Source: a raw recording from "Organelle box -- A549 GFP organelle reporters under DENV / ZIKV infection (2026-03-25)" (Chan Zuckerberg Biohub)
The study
Live A549 human lung adenocarcinoma cells, each well carrying one GFP-tagged organelle marker, were imaged in 3D every 6 hours on a spinning-disk confocal, in two uninfected wells, one Dengue-virus well and one Zika-virus well per marker. The collection pairs organelle reporters with label-free phase across these conditions.

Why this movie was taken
It is one field of uninfected control well B1, one of 18 uninfected fields for this marker (wells A1 and B1), for comparison with 9 Dengue and 9 Zika fields. Left panel: GFP-tagged NPM1, a nucleolus marker, as a maximum projection that may not span the cells' whole depth; gamma 0.7, reduced in size, brightest parts can saturate. Right panel: label-free phase of the same field, one plane. 0.353 µm per pixel. Only 4 frames, at 0, 6, 12 and 18 h after the first; filming began a few hours after virus was added to the infected wells. Cells can move, divide or detach unseen between frames. No correction for bleaching, drift or focus was added. Contrast is fixed across the movies of this marker. Machine-predicted channels are not shown. Nobody chose the field for what it shows; it may be uneventful.

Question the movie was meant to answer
Without virus, what do the NPM1 signal and the cells' number, shape and position look like over 18 h, as a baseline for the infected wells?

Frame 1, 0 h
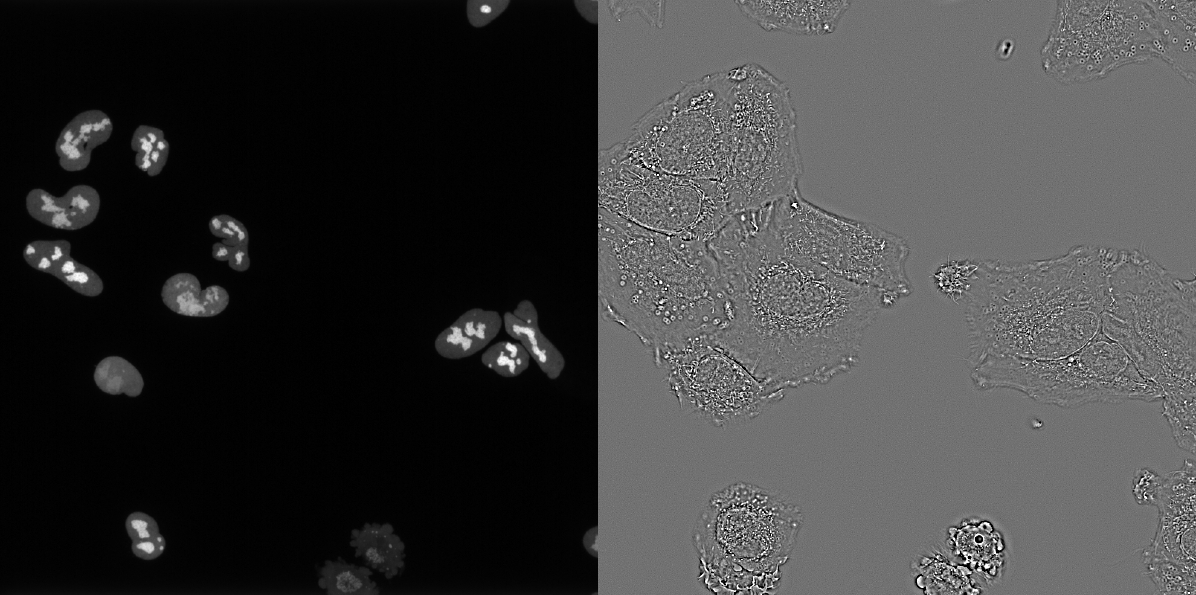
These are uninfected A549 lung adenocarcinoma cells, and GFP-NPM1 reports the state of their nucleoli. NPM1 is known to form pentamers that bind rRNA and ribosomal proteins, helping build the granular outer layer where ribosomal subunits mature. It exchanges constantly with a nucleoplasmic pool, so its distribution is sensitive to rRNA synthesis, stress and mitosis. The experiment asks how much nucleoli and cells change over 18 h without virus.

Most cells are in interphase, spread flat in small contacting islands. Their NPM1 is concentrated in several irregular, lobed nucleoli above a dimmer nucleoplasm, as expected when ribosome production is active, though the movie does not measure synthesis. Many nuclei are indented or multilobed, so irregular nuclear shape is part of this baseline.

The cells are not uniform. In the left island's lowest cell, NPM1 is nearly even across the nucleus with only faint nucleolar patches, and a neighbouring kidney-shaped nucleus is partly similar. Nucleolar stress, a cell-cycle transition or differing reporter expression could each explain this. Two adjacent rounded, blebbing cells are most likely sisters finishing mitosis. Their nucleoli are gone; NPM1 fills each cytoplasm dimly, outlines one compact, granular, chromosome-like mass per cell and forms scattered small foci. In other human cells NPM1 is known to coat mitotic chromosomes in this way [PMC4032110]. Dying cells remain possible from one frame, but the matched pair makes that less likely.

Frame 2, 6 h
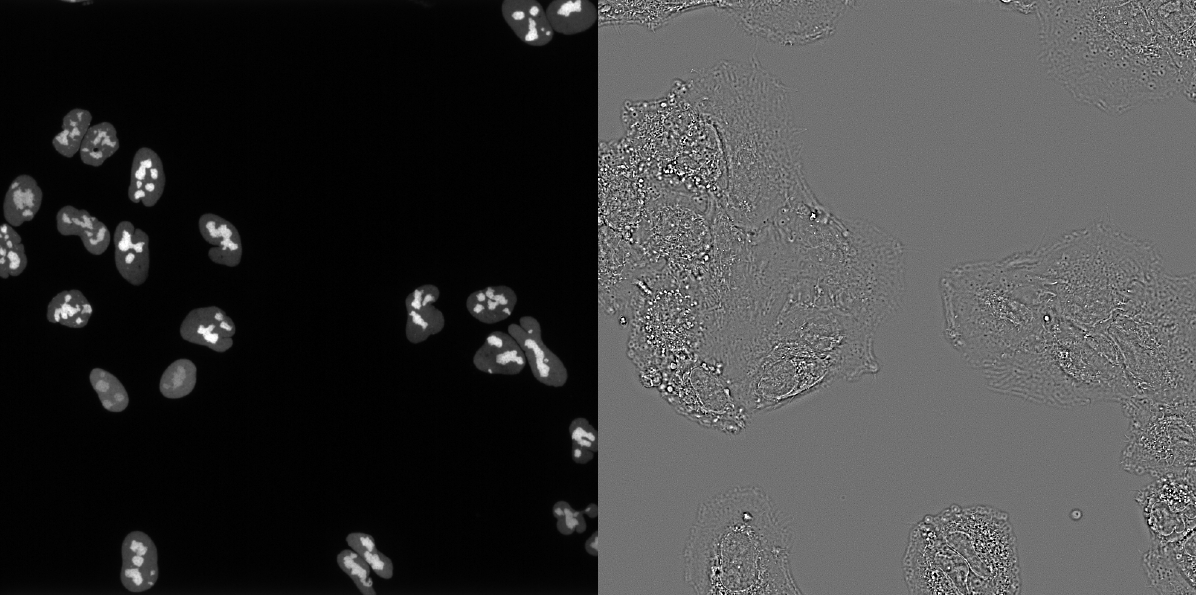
The uninfected population is growing and moving while keeping its nucleoli. The two rounded, blebbing cells were most likely finishing mitosis: close to their position lie two slender, side-by-side nuclei with bright nucleoli. This favours division over death, and implies that dispersed NPM1 returned to rebuilt nucleoli within 6 h. The two nuclei now sit inside one flattened outline, with no cell boundary visible beyond the line where they touch. The sisters may be tightly apposed, or cytokinesis may have failed and left one binucleate cell.

The left island has gone from seven nuclei to twelve, and the right island from three to four. Division probably accounts for much of this. In the left island the large kidney-shaped nuclei of about 290–330 µm² are gone, and none now exceeds about 250 µm². In its upper part, one of them has been replaced by two touching nuclei of about 160 µm² that together hold about as much NPM1. In the right island the largest nucleus has similarly given way to two smaller ones. Entry from outside the field may also contribute, since the gap hides individual histories. Granular, more contrasted cells now fill the left island's outer part, so it is more crowded.

Where one cell had nearly even NPM1, two nuclei now share that weak nucleolar contrast. They are probably its daughters, which would make this a persistent or inherited state rather than a brief cell-cycle phase. The nearby kidney-shaped nucleus, if it is the same cell, now has sharply concentrated NPM1, so its earlier weak pattern was reversible; if it divided instead, that pattern may have been the loosening of nucleoli before mitosis.

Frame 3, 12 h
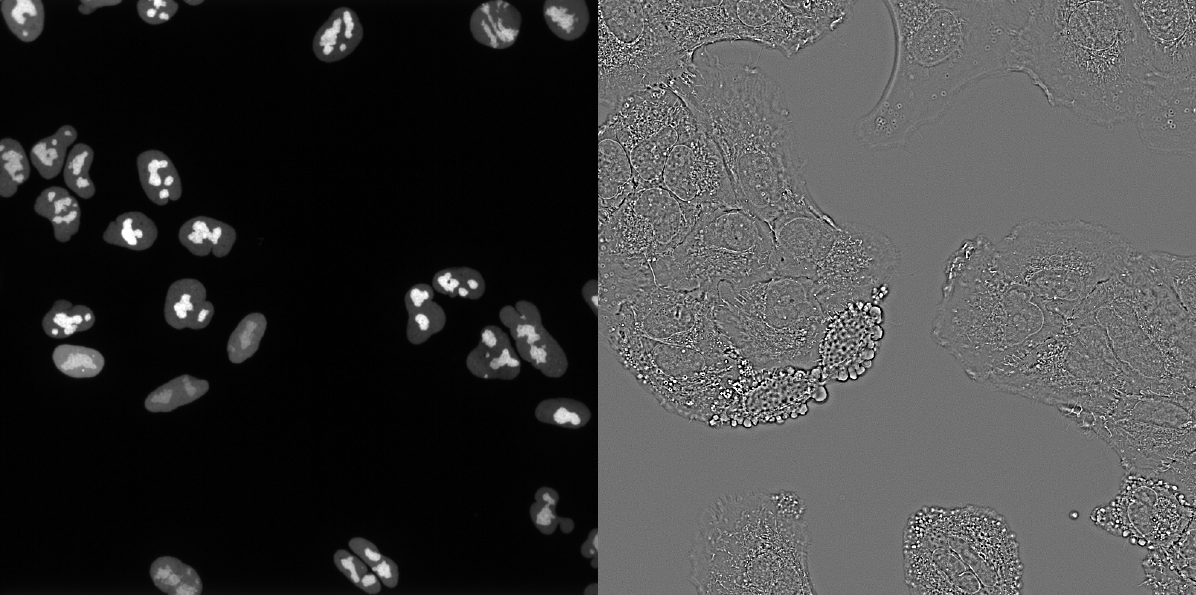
Neighbouring uninfected cells have diverged. Two weak-contrast nuclei, probably the same pair, have kept that state for another 6 h, supporting a persistent difference over a brief cycle phase. Their cells have now contracted at the island's margin and are covered in bulbous blebs, which probably reflects cortical contraction or stress. Intact nuclei with residual nucleoli argue against mitosis and show no fragmentation typical of late apoptosis. A blebby cell in the lower right retains clearer nucleoli, so blebbing does not require weak NPM1 contrast.

A third nucleus at this margin has equally weak nucleolar contrast but an unusually bright nucleoplasm, holding nearly twice as much NPM1 as either of the pair. Its cell is not blebbing strongly, so weak contrast does not require blebbing either. The state is not confined to one reporter level. No such bright nucleus was in view before; its cell may have entered from outside the field or raised its NPM1 level.

Elsewhere the left island holds about as many nuclei as before, and many formerly granular cells have flattened, so granularity is not a one-way decline. Flattening would fit recently divided cells respreading. The number of NPM1 bodies per nucleus shows no common trend: a few nuclei have fewer, compatible with known liquid-like fusion, while others keep or gain separate bodies. Cells at the top have spread into view, one behind a broad lamella, so migration contributes to local counts.

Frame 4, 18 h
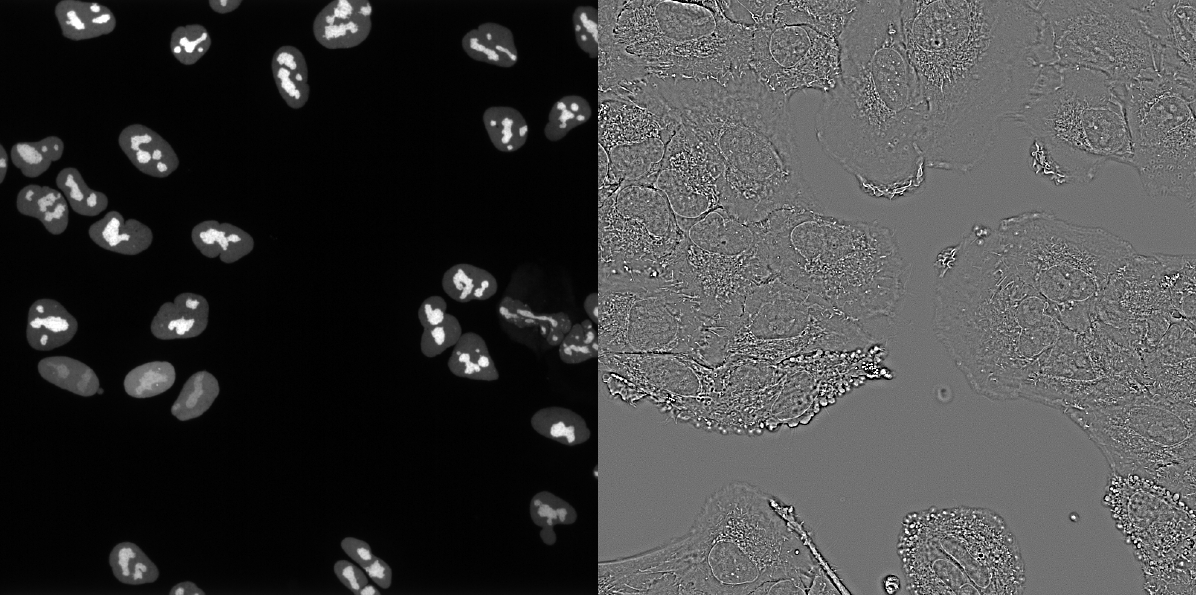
The blebbing at the left island's margin was largely reversible, which argues against those cells dying. The two weak-contrast cells, probably the same pair, have respread into long, granular cells along the edge, where small blebs remain. Their nuclei remain intact and still hold little extra NPM1 in their nucleoli, so this state outlasted the strong blebbing. The nucleus with the bright nucleoplasm, equally weak in contrast, now probably lies between them, implying that cells exchanged neighbours. One of the pair has a small bud at its edge.

Elsewhere in this island most nuclei turned or shifted but kept recognisable nucleolar patterns, so remodelling is slow; fusion is at most occasional.

In the right island, one cell has lost the normal confinement of NPM1 to its nucleus. Where a large elongated nucleus lay, a smaller, crumpled and multilobed nucleus still encloses strand-like nucleoli, while NPM1 spreads dimly through the cytoplasm at about a fifth of the nucleoplasmic level. An enclosed nucleoplasm with coarse nucleoli argues against metaphase. A ruptured or leaky nuclear envelope would explain this best. Recent division with incomplete NPM1 re-import is the main alternative, since another small lobed nucleus lies beside it, but that neighbour has far less NPM1 in its cytoplasm than an equal sister should. Early death cannot be excluded. At the top, more cells have spread in, narrowing the gap, though division there cannot be excluded.

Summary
The nucleolus is known to be a liquid-like assembly in which NPM1 binds rRNA and ribosomal proteins [PMC5827731], exchanges with the nucleoplasm, disperses in mitosis and returns afterwards. These uninfected A549 cells behaved as a growing, moving population that mostly kept this organisation. At 0 h most nuclei held several lobed nucleoli, while two rounded cells had lost theirs and carried NPM1 in the cytoplasm, on a chromosome-like mass and in small foci, most likely as sisters finishing mitosis. By 6 h two nuclei with bright nucleoli lay near the same place inside one visible outline, so nucleoli were probably rebuilt, perhaps in a binucleate cell. Visible nuclei rose from about 16 at 0 h to 25, 31 and 34, including nuclei cut by the edge. Division contributed, most clearly by 6 h when large nuclei gave way to pairs of smaller ones; entry from outside the field was clearest at the top at 12 and 18 h. Two weak-contrast cells blebbed strongly at 12 h and largely respread by 18 h. Most other left-island nuclei turned or shifted with recognisable nucleoli. At 18 h one right-island cell had a crumpled nucleus and NPM1 in its cytoplasm, probably through nuclear leakage, with recent division or early death less likely.

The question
The movie answers this partly. In all four frames, baseline NPM1 is concentrated in irregular nucleoli over a dimmer nucleoplasm, with lobed nuclei common. The baseline also includes weak nucleolar contrast (0–18 h), likely mitotic dispersal (0 h) and one cell with cytoplasmic NPM1 (18 h). All three patterns also occur in other uninfected fields, so none alone would indicate infection. Nuclear number about doubles in view, but the shares of division and migration cannot be measured. Islands stay attached, spread and narrow the gaps, while granularity and blebbing come and go. Six-hour gaps hide most lineages and deaths, the very brightest nucleoli may saturate, and one field cannot show how common each state is or how infected cells differ.

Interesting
1. Weak nucleolar NPM1 persisted for about 18 h in one cell and its probable daughters, and a third, brighter nucleus shared it from 12 h. Similar nuclei, some apparently stable for 18 h, appear in other uninfected fields. This could reflect an inherited reporter or NPM1 state, lasting nucleolar stress or altered rRNA synthesis. Persistence is fairly likely, but identities across gaps are uncertain. Frequent imaging with EU labelling of new RNA and endogenous NPM1 and fibrillarin staining would separate these causes.

2. Two marginal cells blebbed together at 12 h with intact nuclei and then largely respread. This suggests a temporary rise in cortical contractility, perhaps linked to edge movement or shared lineage. Recovery is fairly secure, the cause unknown. Minute-scale imaging with a myosin reporter, ROCK inhibition and a caspase sensor would test it.

3. A lower-right cell kept a strongly lobed nucleus with a small attached or adjacent body from 6 to 18 h, a marginal nucleus showed a bud at 18 h, and a crumpled nucleus appeared to leak NPM1. These may be nuclear blebs, micronuclei and envelope rupture, reflecting lamina weakness or chromosome missegregation. Confidence is moderate, since projection can merge objects and no envelope marker is present. Minute-scale imaging with a cGAS or NLS reporter, and DNA, lamin A/C and lamin B1 staining in 3D, would distinguish them.

